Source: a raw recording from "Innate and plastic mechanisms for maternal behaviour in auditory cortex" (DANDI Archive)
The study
The authors image calcium in excitatory or inhibitory neurons of the auditory cortex of female mice while playing pure tones, recorded pup distress calls, and calls morphed to be faster or slower. They ask how much of the cortex's sensitivity to pup calls is innate, and how experience with pups and oxytocin shape it.

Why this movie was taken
NV119 is a pup-naive virgin female (C57BL/6), never co-housed with pups, serving as a control for hearing sounds under the two-photon microscope on three consecutive days; this is day 1. Trains of 8 kHz tones at several repetition rates were played, but sound times are not stored, so no frame can be matched to a sound. One grey panel shows in vivo two-photon imaging of a calcium indicator (type not recorded) in excitatory neurons; a cell brightens as calcium rises with firing. The clip holds 232 frames, about 0.26 s apart, from 0 to 59.14 s, cut from raw frames 1179-1412 of 1620. It has a 3-frame running mean (0.8 s), which blurs fast changes, slight spatial smoothing, fixed contrast and 1.5-fold enlargement. Motion and bleaching are uncorrected. Scale is not recorded; the picture may be rotated or mirrored.

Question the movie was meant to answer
Do excitatory neurons in a pup-naive female's auditory cortex change their calcium signal while tone trains of different rates are played, and if so which cells and when?

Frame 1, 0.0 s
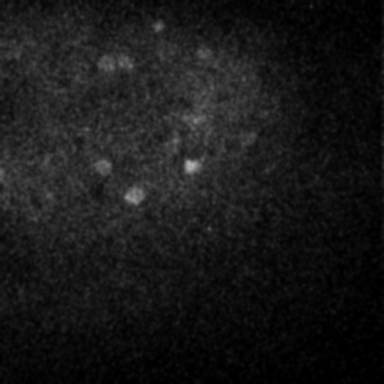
Excitatory neurons of the auditory cortex receive sound information from the thalamus and from one another, and each spike opens voltage-gated calcium channels. In other work, calcium in the cell body rises within tens of milliseconds of firing and the indicator signal fades over a second or so, so a burst becomes a brief glow and single spikes can go unseen. Local inhibition and synaptic depression normally limit how well these cells follow repeated tones, and many fire sparsely or prefer frequencies other than 8 kHz. The recording asks which cells in this pup-naive female change calcium during tone trains of different rates, without telling us when the tones came.

At the start, only a few cell bodies stand out: two bright neurons, a dimmer one near the brighter pair, two touching neighbours and some faint somata. Around them lies a diffuse glow, probably neuropil, the mesh of labelled dendrites and axons plus out-of-focus cells. Most neurons are probably quiet, weakly labelled or out of plane. The brightest may be firing, but high indicator content or raised resting calcium would look the same; only a rise and fall against each cell's own baseline can tell. The dark flank probably reflects poor labelling or optical access, not silent cortex.

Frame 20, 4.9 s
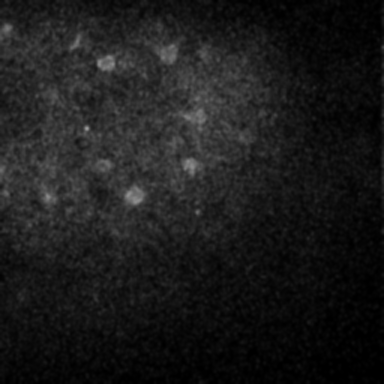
A sparse group of excitatory neurons appears to fire nearly together at the end of this interval. Between 4.1 and 4.9 s, one of the two touching neurons, a soma beside that pair that was barely detectable before and a cell near the dim neuron all brighten, along with a short process, probably dendrite. The touching partner stays faint, so neighbours are not recruited equally. Shared thalamic or recurrent input, from a tone or from spontaneous activity, could drive such a group. A small shift in focal depth could also reveal several structures at once, and a new dark round gap and changed cell outlines make this a real possibility; a decay over the next second or so would favour calcium.

Earlier, a cell at the field edge brightens and dims separately from this group. The brightest neuron fades mostly over the first 1.5 s, as if clearing calcium from earlier firing, while the other bright neuron stays steady, suggesting high indicator content or resting calcium.

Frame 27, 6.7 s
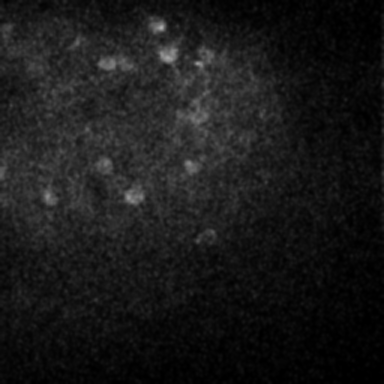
Firing now spreads to further excitatory neurons while the first group starts to clear its calcium. The brightened touching neuron and the cell near the dimmer neuron both peak near 5.4 s and fall over the next second, the touching neuron to about its partner's level by 6.1 s, and the nearby process and a bright punctum fade with them. The pair's larger neighbour dips and then rises again by 6.7 s, as a second burst would make it do. A soma beyond that neighbour is faint at 5.6 s, bright by 6.1 s and still bright at 6.7 s, and a thin-rimmed cell farther off brightens modestly from about 5 s and is already fading. Its rim suggests a section through cytoplasm around a nucleus that excludes indicator.

The staggered onsets over about a second suggest recurrent relay, different response delays or a spread of spike times to one input; a tone or spontaneous activity could start it. The tissue moves sideways by less than a tenth of a soma's width and the steady bright neuron and its dimmer neighbour hold their signals, so movement is unlikely to create most of this turnover. The fine background texture does change a little, so a small depth shift may still add to the faintest new structures.

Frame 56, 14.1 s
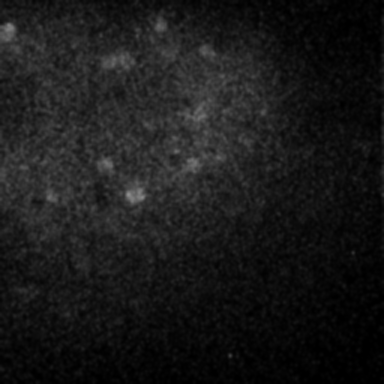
Most of the imaged excitatory neurons are now clearing calcium, with no shared rise that would suggest a broad response to a tone train. The soma beyond the pair's larger neighbour has lost about half its signal by 8.2 s, the cell low on the opposite side is nearly back to its starting level and the thin-rimmed cell fades too. The larger neighbour falls more gradually, halving in just over three seconds, and is nearly lost by 12.8 s. The tissue holds still and its background texture is at its most stable from about 8.5 to 13.5 s, so these slow falls are better explained by tapering firing or a slowly decaying indicator than by drift. The neuron that was brightest at the start also dims further and settles at a low level by about 10 s.

A neuron at the field edge is the best candidate for repeated firing: it is bright at 7.9 s, dims, rises slightly near 12.5 s and is bright again at 14.1 s. The soma beyond the larger neighbour and the low cell also partly recover at 14.1 s. Shared input could recruit all three, but the tissue slips slightly from 13.8 s, so movement may contribute. The larger neighbour and rimmed cell stay dark. The steady bright neuron again barely changes, arguing against a field-wide loss of signal.

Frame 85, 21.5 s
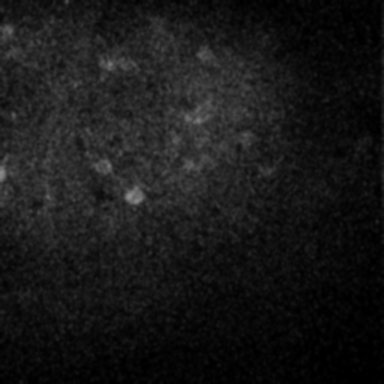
A neuron beside the dark flank gives the clearest sign of firing so far. Undetectable at 15.4 s, its soma and a long process, probably a dendrite, are bright at 16.6 s, while the steady bright neuron and its dimmer neighbour keep their places and rough outlines. The process is faint by 17.9 s and lost by 18.9 s, whereas the soma fades slowly and is barely visible at 21.5 s. A burst that also invades the dendrite would explain this: thin dendrites usually clear calcium faster because they have more membrane per volume. The slow somatic tail suggests a strong burst or some continued spiking. A tilt in focus is less likely but not excluded.

A soma beyond the touching pair dims by 15.4 s, rebrightens at 16.6 s and then fades, so the two may share input, a tone or spontaneous activity. The edge neuron fades and partly recovers out of step, and another edge cell appears by 18.9 s. Activity remains sparse and cell-specific.

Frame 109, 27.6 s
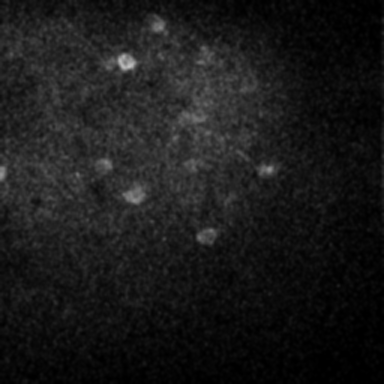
A sparse set of excitatory neurons fires within about two seconds, after several quieter seconds. The neuron beside the dark flank, nearly lost at 25.6 s, brightens again with its process by 26.6 s. By 27.6 s the process is fading while the soma persists, as in its event near 16.6 s. This repeat strengthens the case for bursts that invade the dendrite. The soma beyond the touching pair rises with it, as before; it is the same cell that brightened near 6 s, so its three rises come about 10 s apart. The edge cell that first appeared near 19 s rebrightens too. Shared input is plausible, and the spacing would suit regularly repeated tone trains, though an internal rhythm could do the same.

Recruitment then spreads: from 26.4 s one touching neuron brightens, steeply by 27.6 s, and the rimmed cell seen near 6 s brightens again in the same place. The touching partner stays faint, so the response is cell-specific. Repeated rises in unchanged positions favour calcium, although the tissue slips slightly around 25.6 s.

Earlier, two puncta near the dimmer neuron glow from about 23.6 s and fade by 26.6 s, perhaps dendrite or axon segments active separately.

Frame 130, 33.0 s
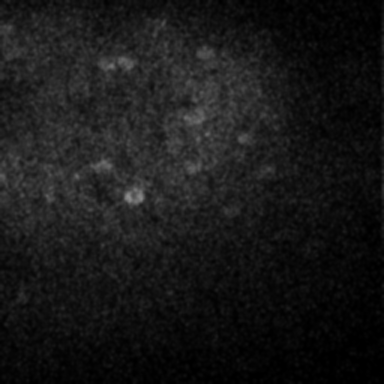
The sparse group's firing now winds down, after two more excitatory neurons join late. Between 27.6 and 28.7 s, a neuron near the one beside the dark flank and a cell toward the field edge, the low cell that also brightened near 5 s, rise from almost nothing. The first fades steeply by 30.2 s but keeps a faint tail to 33.0 s, while the second is already weaker at 29.4 s. Staggered onsets suggest recurrent relay or different response delays, though separate spontaneous bursts are possible.

The rimmed cell dims steadily and is lost by about 31 s, while the flank neuron and the active touching neuron fade over four to five seconds, the latter to about its partner's level. Because the steady bright neuron and the pair keep their places, these decays favour calcium clearance in all three. Such long tails imply tapering spiking or a slow indicator.

The first field-edge neuron, quiet since about 24 s, rises modestly again from 31 s, out of step with the rest. Near the dimmer neuron, a punctum glows at 31.2 and 32.3 s without its soma brightening, perhaps local activity in a dendrite or axon.

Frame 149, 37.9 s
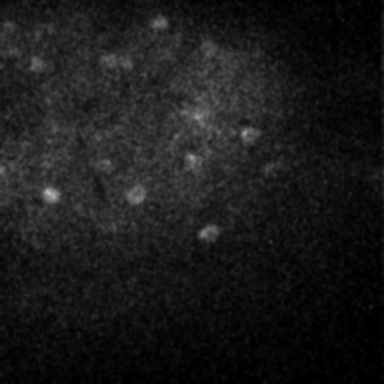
Sparse firing resumes after about two quieter seconds, with excitatory neurons joining one by one rather than as a single volley. By 35.3 s, the low cell, on the far side of the dimmer neuron from the steady bright one, brightens; it sags by 37.4 s and is far brighter at 37.9 s, suggesting two bursts, with calcium building on an uncleared remainder or a stronger second burst. The rimmed cell at the low margin of the labelled tissue, last active near 28 s, is faint at 36.4 s, peaks at 37.1 s and is already weaker at 37.9 s, a rise and fall expected of a burst. The soma beyond the touching pair rises through 37 s, about 10 s after its previous event and for the fourth time at that spacing, and a faint cell toward the opposite edge brightens with it. That regularity is what a repeated stimulus could impose, or an internal rhythm.

At 37.9 s, two cells nearer the dark flank begin to brighten: the neuron that fired at 28.7 s and, only slightly, the one that was brightest at the start. Shared input could link these late responses, but the steady neuron and its dimmer neighbour dip together and the tissue has begun to slip sideways, so movement may contribute to the last half second. The earlier onsets precede that slip.

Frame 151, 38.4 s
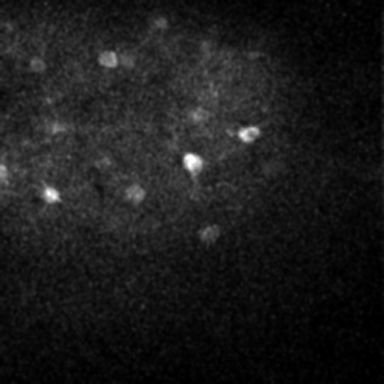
Several excitatory neurons very probably fire together, just as the imaged tissue slips. The rounded neuron toward the dark flank, which was brightest at the start and dim since about 10 s, gains about fivefold within half a second and shows a short lower process, probably a dendrite. The neuron nearer the flank and one touching neuron roughly double, the low cell beyond the dimmer neuron climbs further, and a cell at the field edge and a soma between it and the touching pair start to rise. The touching partner stays faint, so recruitment remains cell-specific. A burst opening many voltage-gated calcium channels would explain such fast, large gains.

Movement is a real confound. The somata shift sideways by perhaps a quarter of a cell's width, the background texture changes, and the dimmer neuron weakens, so the optical section has altered too. But the steady bright neuron recovers its usual level rather than gaining, which a favourable refocusing of the whole layer would not predict. The rimmed cell and the soma beyond the touching pair dim, fitting the end of their bursts, the new section or both. In other mice, tones trigger small whole-body twitches (PMC13326863), so firing and movement could share a cause here.

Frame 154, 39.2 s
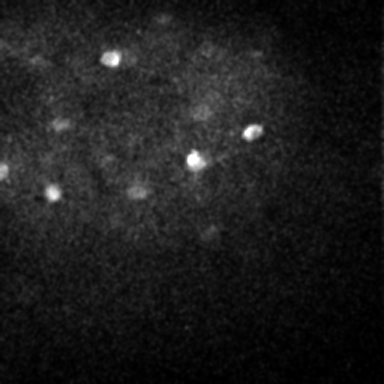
The new volley is still building in some excitatory neurons while the tissue keeps moving. The active touching neuron doubles its signal step by step from 38.4 to 39.2 s, while its partner stays faint. The soma between that pair and the field edge also climbs, and the low cell beyond the dimmer neuron stays very bright. The steady bright neuron shows no such gain, so firing is the best account of these rises, with refocusing as a contributor.

The rounded neuron is bright enough to saturate the display by 38.7 s and dips a little afterwards, and the neuron nearer the dark flank stays intense, so the filling-in of its dim nucleus may reflect saturation as much as a new section. Nearly all somata shift the same way, the rounded neuron loses most of its lower process, probably a dendrite, and a faint process links its direction to the flank-side neuron. Those changes of outline do point to a different slice through the cells.

The rimmed low-margin cell keeps fading, through calcium clearance, loss of focus or both, and the edge neuron weakens slightly.

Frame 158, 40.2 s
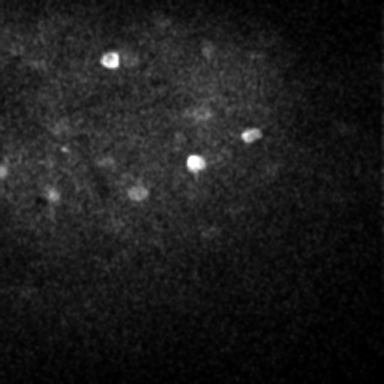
The low cell beyond the dimmer neuron is now losing its calcium signal: it halves within about a second from 39.2 s and is a small remnant by 40.2 s, in nearly the same place. That fits the end of its burst, as pumps and exchangers clear calcium after spiking slows. A smaller soma nearer the touching pair fades alongside it, so both may have stopped firing together, but both could also be leaving focus.

Other members of the volley hold. The active touching neuron reaches its peak near 39.8 s and only then begins to dim, and its pale nucleus is visible again by 39.7 s inside a bright rim. The rounded neuron dips and recovers, staying saturated, while the neuron nearer the dark flank dims modestly. Calcium in these cells is therefore still high, and each follows its own time course, which a single change of focus would not produce.

Tissue movement is still the caution. The somata slip partly back, the rounded neuron trades an upper bump for a smooth outline with a short lower process, and the outline of the steady bright neuron sharpens. A punctum that emerges from 39.7 s could be a dendrite or axon crossing into the plane.

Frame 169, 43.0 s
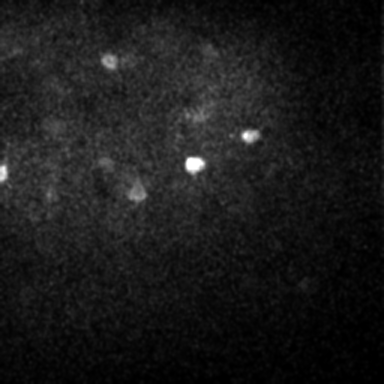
The active touching neuron is now clearing calcium after its burst: its cell body dims gradually from 40.2 to 43.0 s, losing about two fifths of its signal, while its pale nucleus, bright rim and position stay recognisable. Its partner stays faint, the steady bright neuron does not dim and the background texture is stable again, so neither bleaching nor a focus change explains the decline. The low cell beyond the dimmer neuron fades further.

Firing continues elsewhere. The neuron nearer the dark flank dims to 41.0 s and then rises again by half by 41.7 s, the mark of a second burst; it is still bright at 43.0 s. The edge neuron then fires: it is weak until 42.5 s and intensely bright by 43.0 s, with no comparable rise in its neighbours, which suggests cell-specific drive rather than broad recruitment by a tone. The steady bright neuron's body looks triangular at the same moment, probably a section nearer the base of its apical dendrite, so a small depth shift may add to that jump.

The rounded neuron stays saturated throughout, implying continued spiking or slow clearance.

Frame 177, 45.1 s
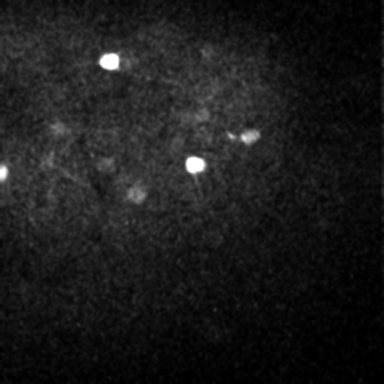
The active touching neuron fires again, in the strongest rise it has shown since its calcium began clearing. Its soma holds a moderate signal with a paler nucleus through 44.0 s, then roughly doubles to an intense glow by 44.8 s and stays so at 45.1 s, in the same place and with its partner still faint. A burst opening many voltage-gated calcium channels would explain this. The nucleus probably disappears because the signal saturates the display, so its filling-in need not mean refocusing.

It is not alone. The neuron nearer the dark flank, which had been clearing calcium, turns up again after 44.5 s together with a punctum beside it, and the soma between the touching pair and the field edge rises from almost nothing by 45.1 s. Fine processes near that soma and the rounded neuron's lower process emerge at the same time. The tissue moves little and its background texture hardly changes, so a shared drive to a small group is likelier here than refocusing, though a slight shift could help the thin processes into view.

The edge neuron peaks near 43.8 s and then weakens, a burst followed by clearance that favours firing over a passing depth shift.

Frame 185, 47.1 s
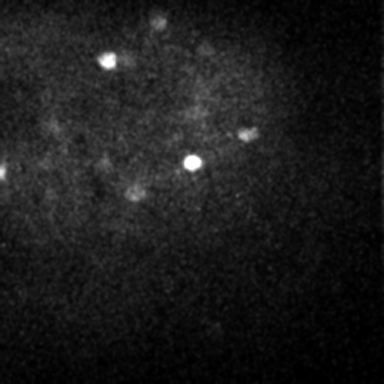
One more excitatory neuron, the soma beyond the touching pair, fires again on schedule. It emerges at 46.1 to 46.3 s and is strong by 46.9 s, reaching nearly the level of its earlier events, and about 10 s after the last of them; this is its fifth rise at that spacing. Few other somata rise with it, so even if a tone train recurs at this interval, recruitment is not broad.

The active touching neuron keeps a saturated soma through 46.3 s and looks slightly weaker and uneven at 47.1 s, while its partner stays faint. Because the display is saturated, its calcium could have started falling earlier, and because the dip comes as the tissue moves, clearance is not established. The soma between the pair and the field edge peaks near 45.3 s and is halfway back by 46.6 s, as after a short burst; the neuron nearer the dark flank declines too. The edge neuron, after a brief upturn near 46.1 s, ends about where it was at 45.3 s.

The punctum beside the neuron nearer the dark flank fades steadily from 45.3 s, and the rounded neuron's lower process goes too, through clearance, drift or both. Most somata slip the same way by 47.1 s, but the soma beyond the pair was already rising before that.

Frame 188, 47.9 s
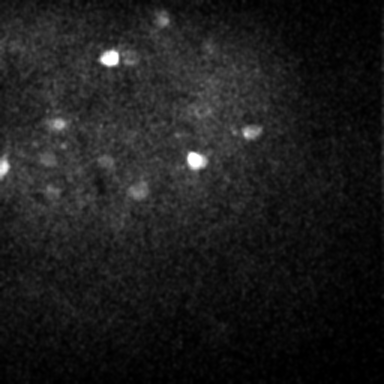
Another small set of excitatory neurons brightens while the imaged layer slips again, so firing and movement are mixed. Between 47.1 and 47.9 s nearly all somata shift the same way by about a quarter of a cell's width, the rounded neuron gains a dimmer shoulder, and the touching partner resolves into a faint rim around a dark nucleus. Several dim somata between the dimmer neuron and the field edge emerge alongside, most easily explained by entry into focus. The edge neuron's small recovery may also be its body sliding into view.

The soma between the touching pair and the edge neuron is the best candidate for firing: its signal nearly quadruples in under a second, far outpacing its neighbours, and it has brightened at this site twice before, near 39 and 45 s. Its outline also sharpens, so the size of the rise is uncertain.

The active touching neuron is uniformly bright again by 47.6 s, which suggests that its dip at 47.1 s came from movement or was followed by renewed spiking. The soma beyond the pair stays at its peak, so its burst has not yet begun to decay. The steady bright neuron, by contrast, does not brighten.

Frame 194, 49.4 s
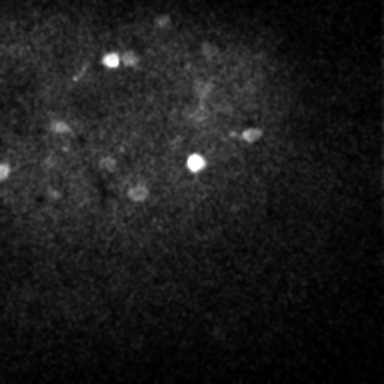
The touching partner, quiet since its event near 28 s, brightens as the slip reverses, probably in a burst of its own. Its signal nearly doubles between 47.9 and 48.6 s and stays high at 49.4 s, while the other touching neuron remains saturated beside it, so both are now active at once. Its rim fills in at the same time, and the tissue is still moving, so refocusing may add to the gain, but the steady bright neuron shows no matching rise.

The soma between the pair and the edge neuron dims a little and then holds most of its signal while its compact outline turns into a wedge with a tapering tail by 48.6 s. The reshaping shows a new section; the sustained signal leaves a burst with slow clearance quite possible. The soma beyond the pair loses over a third of its signal in nearly the same position, a good fit to calcium clearance.

The rounded neuron loses its shoulder and shows a short lower process from 48.1 s that is almost gone by 49.4 s, and the steady bright neuron opens into a rim around a dark nucleus. A thin process near the pair emerges at 49.2 s and is clear by 49.4 s, probably a dendrite, either entering focus or carrying local calcium.

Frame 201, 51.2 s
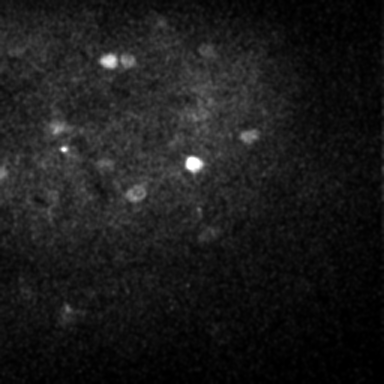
Activity in both touching neurons now passes its peak. The active one, saturated until about 49.9 s, weakens and becomes uneven from 50.2 s, and its partner reaches its own maximum at 50.2 s before starting down. The soma beyond the pair keeps fading and the edge neuron weakens. The tissue has nearly settled and its background texture is stable, so clearance after firing is the likelier reading, with slight drift a possible contributor.

The rimmed cell at the low margin gives a new burst. It is nearly invisible at 49.4 s, strongest near 50.2 s and much fainter by 51.2 s, in about the same place as its events near 6, 28 and 37 s. A punctum between it and the rounded neuron glows with it, as one did near 5 s, perhaps a dendrite of this or another cell. The cell's outline also loosens, so brief passage through focus could help.

A punctum near the wedge-shaped cell is faint until 50.7 s, then brightens sharply. It stays put, which fits local calcium entry in a dendrite or axon, but a process crossing the plane could look alike. The process near the pair peaks near 50 s and then disappears, and the steady bright neuron's dark nucleus sharpens, so focus may still change a little. No broad response to a tone is evident.

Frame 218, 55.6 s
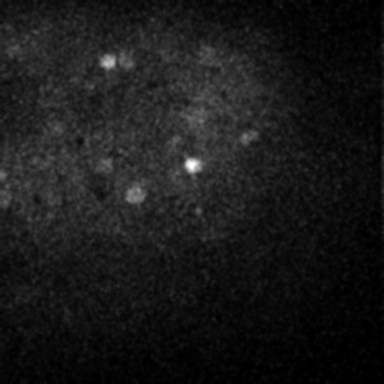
The sampled excitatory neurons are mostly winding down, with one clear exception and no shared rise to suggest a broad tone response. The neuron nearer the dark flank dims until 51.7 s and then brightens again by over half, peaking at 52.7 s, before fading to 55 s; with its neighbours still, this looks like a small new burst. The punctum near the wedge-shaped cell weakens in place by 52.0 s, is faint at 52.7 s and nearly gone by 53.3 s. After its sharp rise, this strengthens the case for brief calcium entry in a dendrite or axon followed by clearance, though a process leaving focus is still possible. The wedge-shaped cell fades more slowly beside it.

The active touching neuron dims gradually to 55.6 s, with small upturns near 52.7 and 55 s, which fits tapering spiking. Its partner declines and the rounded neuron, saturated for over ten seconds, now starts to fall as well. The steady bright neuron keeps its signal, so these losses are better explained by calcium clearance than by depth drift or bleaching.

The steady neuron's dark nucleus fills in by 52.0 s, and a thin process between it and the rounded neuron, probably a dendrite, comes and goes, more like movement through focus than repeated firing.

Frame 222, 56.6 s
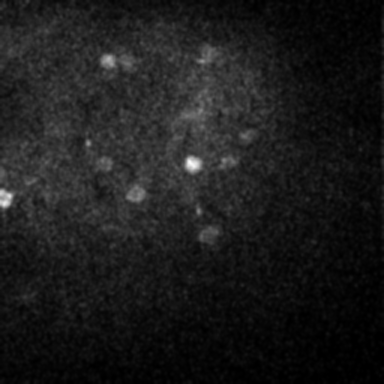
A neuron cut by the field edge fires, probably a strong burst, ending the quiet spell. Its soma goes from faint to a bright cytoplasmic rim around a dark nucleus by 55.8 s, peaks near 56.3 s and stays high, a rise far larger than its neighbours'. A thin process nearby, possibly its dendrite, shows from 55.8 s, is brightest by 56.3 s and weaker by 56.6 s while the soma persists, consistent with faster dendritic clearance.

Other structures join within a second. The rimmed cell at the low margin of the labelled tissue rises again from 56.3 s, preceded by the punctum that also accompanied it near 50 s; because this cell has brightened repeatedly in the same place, later recruitment is at least as likely as entry into focus. A soma between the rounded neuron and the dark flank also emerges from 56.3 s, and with no earlier history it could be either.

Tissue movement is slight but present. The background texture changes, the dark round gap, probably a small vessel, fades as a short process brightens beside it, and the steady bright neuron's dark nucleus reopens. The touching pair shows no matching rise, so nothing suggests a broad tone response; if an input is shared, it reaches only a few cells.

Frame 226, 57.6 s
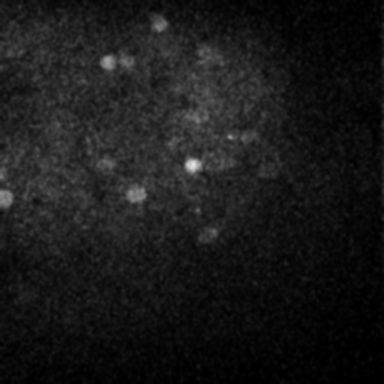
The soma beyond the touching pair fires once more, toward the margin of the labelled tissue, where it has brightened before. Undetectable at 56.6 s, it is faint at 56.8 s and clear by 57.3 to 57.6 s, while the pair barely changes. This is its sixth rise, and the spacing has stayed near 10.2 s throughout, too regular for independent bursts. A repeated sound, such as successive tone trains, or a slow internal rhythm could pace it; the tissue is nearly still now, so passage through focus is an unlikely cause.

The burst in the neuron cut by the field edge is ending: its soma loses about half its signal from 56.6 to 57.6 s and its nearby process, possibly a dendrite, is lost by about 57.1 s. Pumps clearing calcium would explain this order, although the soma's dark nucleus also fills in, so refocusing may contribute. The rimmed cell at the low margin peaks at 56.8 s and fades too, as after its earlier events.

The soma between the rounded neuron and the dark flank loosens into a faint outline, which clearance or passage through focus could produce. A punctum appears beyond it from 56.8 s and persists, perhaps a dendrite or axon segment. Only a few cells take part, so nothing suggests a broad tone response.

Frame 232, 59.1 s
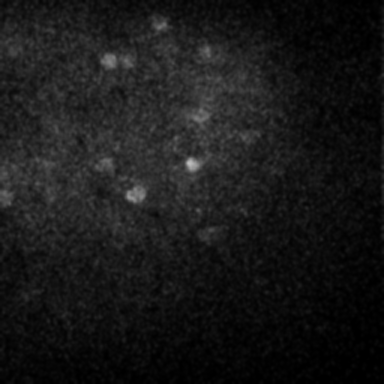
Recent activity in the sampled excitatory neurons is winding down, and no new burst is evident as the recording ends. The neuron cut by the field edge dims quickly to about 58.4 s and is weak by the end, consistent with calcium clearance after its burst. The soma beyond the touching pair fades more gradually in place, as after its earlier events. The rounded neuron keeps losing calcium and is back near its level at the start of the recording, and the active touching neuron declines beside its partner. The punctum near the dark flank is almost gone by 58.1 s, as a small dendrite or axon segment could clear calcium rapidly. The steady bright neuron holds its signal, so bleaching or a field-wide loss of focus is not the cause.

Focus still changes slightly: the rounded neuron briefly widens, with a small process or punctum beside it around 58.1 to 58.4 s. A soma between it and the touching pair blurs and re-forms by 58.9 s, so drift may contribute to the fainter losses.

Overall, sparse, cell-specific bursts are very likely, and several cluster about every 10 s. Without sound times the movie cannot show whether tone trains or their rates set that pace.

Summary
Excitatory neurons in auditory cortex integrate thalamic and recurrent input; spiking opens calcium channels, then pumps and exchangers clear the calcium. Activity here was sparse and cell-specific, in small staggered groups near 5 to 7, 16 to 19, 26 to 29, 36 to 39, 43 to 50 and 56 to 57 s. The soma beyond the touching pair rose in every group, about 10.2 s apart. The neuron beside the dark flank brightened with a process, probably its dendrite, near 16.6 and 26.6 s, the process fading first. The rimmed low-margin cell rose near 6, 28, 37, 50 and 57 s.

From 38 s the strongest activity came: the rounded neuron toward the flank gained about fivefold and stayed saturated for over ten seconds, with one touching neuron and the neuron nearer the flank also very bright. The tissue slipped sideways by about a quarter of a soma's width at 38 to 39 s and again at 47 to 48 s, and the optical section changed somewhat. The steady bright neuron kept its level from start to end, so movement or bleaching cannot explain the largest changes.

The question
Partly. Some excitatory neurons very probably changed their calcium signal. The best candidates are the soma beyond the touching pair (six rises, 5.8 to 56.9 s), the flank neuron (16.6 and 26.6 s), the rimmed cell, the two touching neurons (one at 5, 39 and 45 s, the other at 28 and 48 to 50 s), the neuron nearer the flank (28.7, 38 to 39, 41.7 and 52.7 s), the rounded neuron (from 38 s) and the edge neurons (19, 26, 43 and 56 s). The 10 s clustering suits regularly repeated tone trains, but sound times are missing, so neither tones nor their rates can be shown to be the cause. No broad response appeared, and the faintest events around 38 and 47 to 49 s may be movement.

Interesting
1. One neuron keeps time. The soma beyond the touching pair rose six times, 9.5 to 10.6 s apart, and onsets in the other cells also grouped near this spacing. It may follow the trains reliably while most cells join only some of them; a slow internal rhythm is the alternative. I am confident of the spacing, and only moderately that sound sets it: bursts also clustered in a day 2 pup-call recording from this mouse, but not at this spacing. Logged sounds and silent controls would test it.

2. Large movements and the strongest firing coincide near 38 s, and the tissue slips again near 47 s. In other mice, pure tones trigger whisking and whole-body twitches (PMC13326863), so one sound could cause both; arousal or a new depth could also contribute. Confidence is low. Recording pupil, whiskers and a calcium-insensitive reference marker would separate these.

3. The touching neurons are mostly active at different times: one at 5, 39 and 45 s, its neighbour at 28 s, with overlap only from about 48 to 52 s. Neighbours in mouse auditory cortex often prefer different frequencies (PMC7269667), but here that is a guess. I am confident of the difference and moderately that it is firing. Motion-corrected imaging with time-stamped tones of several frequencies would test it.

